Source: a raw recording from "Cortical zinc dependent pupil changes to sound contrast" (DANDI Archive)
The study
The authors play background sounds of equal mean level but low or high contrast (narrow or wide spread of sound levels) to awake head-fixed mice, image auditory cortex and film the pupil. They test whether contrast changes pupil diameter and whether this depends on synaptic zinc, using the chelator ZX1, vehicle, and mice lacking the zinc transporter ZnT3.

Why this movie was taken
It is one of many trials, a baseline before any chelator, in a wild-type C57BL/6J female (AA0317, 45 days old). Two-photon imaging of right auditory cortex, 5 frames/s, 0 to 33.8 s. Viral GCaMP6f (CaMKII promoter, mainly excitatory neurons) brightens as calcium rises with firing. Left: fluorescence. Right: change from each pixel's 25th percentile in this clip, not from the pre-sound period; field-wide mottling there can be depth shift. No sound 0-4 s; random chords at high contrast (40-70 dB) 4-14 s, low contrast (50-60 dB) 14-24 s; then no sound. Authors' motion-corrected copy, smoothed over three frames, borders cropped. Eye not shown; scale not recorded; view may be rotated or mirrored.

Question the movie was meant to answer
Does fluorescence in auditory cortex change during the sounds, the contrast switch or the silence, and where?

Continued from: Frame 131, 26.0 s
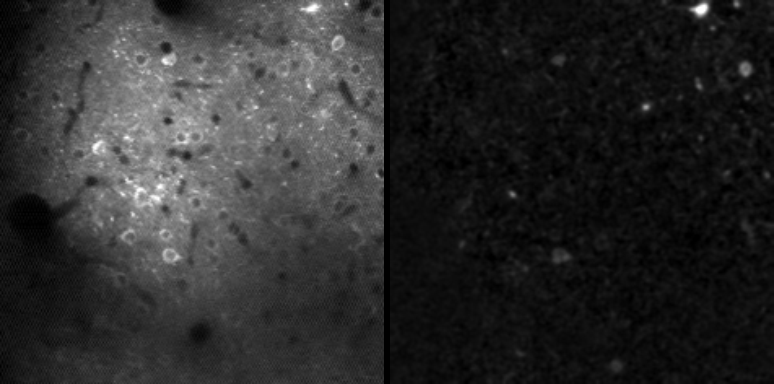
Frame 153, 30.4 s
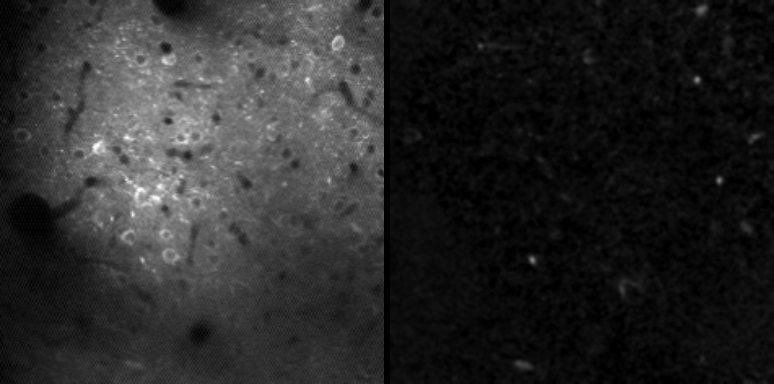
The cortex, two to six seconds into the silence, lets its longer-lasting signals decay while neurites take over as brief events. The neuron that fired around offset is near baseline by 26.8 s. The body with tapering processes dims gradually from 26.2 s and is much weaker by 27.4 s, as expected when firing slows and GCaMP6f decays, then lifts again modestly at 29.2-29.4 s, suggesting a smaller second burst. The soma beside the small dark disc also loses its weak lift by 29.0 s.

Around 26.4-27.2 s the large vessel's branch partly fades and ringed somata emerge beside it, so the plane shifts, in the opposite sense to the earlier darkening there. At 28.2 s the diffuse lift has thinned, yet four compact spots, some tailed, shine near the field margin beyond the large vessel, then vanish by 29.0 s. They may be one neuron's dendrite or axon crossing the plane repeatedly during a burst; little-changed vessel outlines favour this over drift, without excluding it.

A tapered body in the dim region appears by 29.0 s and weakens by 30.4 s, when separate spots and faint rings emerge. No shared rebound follows the sound in this period.

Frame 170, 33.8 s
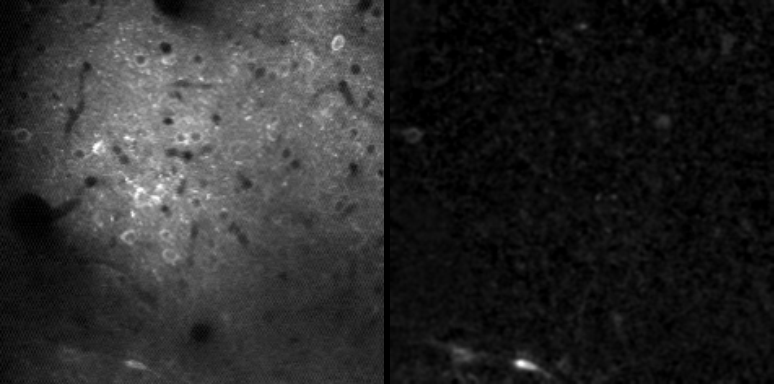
In the last seconds of silence, the cortex stays sparse, and a few neurons take brief turns. A ring-shaped neuron in the dim margin nearer the large vessel, distinct from the cell that burst at 22.8 s, climbs to a peak at 31.6 s with its centre dark. It falls sharply by 32.2 s, rises again to a smaller peak at 33.0 s and fades, as two short bursts with GCaMP6f clearance between them would produce. The small forked body in the dim region is absent at 31.0 s, bright at 31.6 s and nearly gone by 32.4 s. It appeared in the same place three times during the chords, so whatever drives it does not require sound.

The elongated, tapered body at the field edge, seen since 29.0 s, brightens again by 31.0-31.6 s, dims, then surges by 33.8 s along with its tapering process. Renewed firing fits its repeated peaks, but a similarly oriented neighbour with processes emerges at the same time, so drift may contribute.

Single-cell events like these occurred before, during and after the chords, so they do not by themselves mark sound.

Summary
Auditory cortex turns thalamic and local synaptic input into spikes; calcium enters firing neurons, GCaMP6f brightens, and the signal fades as calcium clears. Here excitatory firing was sparse and rotated among cells, over occasional shared neuropil lifts. The largest lift, about 18%, came at 0.4-0.6 s in silence and faded by 1.8 s; almost nothing darkened and vessels kept their outlines, so a shared calcium burst is likelier than a depth shift. One soma outlasted it. After onset, neuropil rose again and two ring-shaped neurons followed by 5-6 s. The one beside the small dark disc stayed active, with a dip near 9.8 s, until about 20.6 s. A compact body at the field edge rose from 6.4 s, peaked at 10.6 s, weakened without going dark at 14-16.4 s, recovered from 16.6 s and fell to rest within about 1.5 s of offset. Other neurons peaked at 22.8, 24.2 and 25.4 s. A small forked body flickered at 9.6, 17.2, 19.8 and 31.6 s, with and without sound.

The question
Partly. A diffuse lift of about 6%, strongest on the largest vessel's side, followed onset, and one of about 4% surrounded offset; the switch brought only about 1%. Neither is conclusive, because the 0.4 s lift was larger without sound, one of about 7% came at 22.2 s within the chords, and the vessel branch changed with the onset, 22 s and offset lifts. In single trials from four other untreated mice, one showed a similar rise at onset. Two showed rises at or just before a low-to-high switch; two with the high-to-low order used here showed none. Fluorescence also changed in scattered somata and neurites in every epoch. The clearest somatic signals are the two neurons at 11.2 s and the filled soma at 22.8 s. The cell peaking at 24.2 s is suggestive of offset only. The recorded pupil widened from 99 to 108-112% after onset, stayed near 105-107% across the switch and averaged 121% over 22-24 s. One trial without chord timing cannot tie any cell to contrast, and it does not test zinc.

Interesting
1. Activity that ends with the sound: the compact body was raised for some 17 s under both contrasts, with several fresh rises, and fell to rest just after offset. This could mean repeated chord drive or state-dependent firing. I am fairly confident it is calcium, but not of its cause, since it began two seconds after onset. Aligning repeated trials to chord identity, with silent controls and targeted recordings, would test it.

2. Active cells hidden at rest: the compact body and the 22.8 s neuron are barely visible at 0.0 s, whereas most of the brightest resting bodies change by 15% or less. Low resting calcium or weak expression could explain this; bright rings may be overexpressing or unhealthy. Confidence is moderate, because the soma beside the dark disc is both bright at rest and active. A static red marker co-expressed with GCaMP, plus response statistics across trials, would separate these.

3. Vessel-branch darkening: a patch beside the large vessel opened near 5 s and from 21.8 to 23.6 s, both times as the pupil widened, and reversed near 27 s, when the branch faded and new somata appeared. That reversal favours tissue movement, perhaps with arousal; spontaneous and sound-triggered twitches in mice come with pupil dilation (PMC13326863). Vessel dilation remains possible. Confidence is moderate for movement, low for its cause. A plasma dye, volumetric imaging and locomotion records would distinguish them.

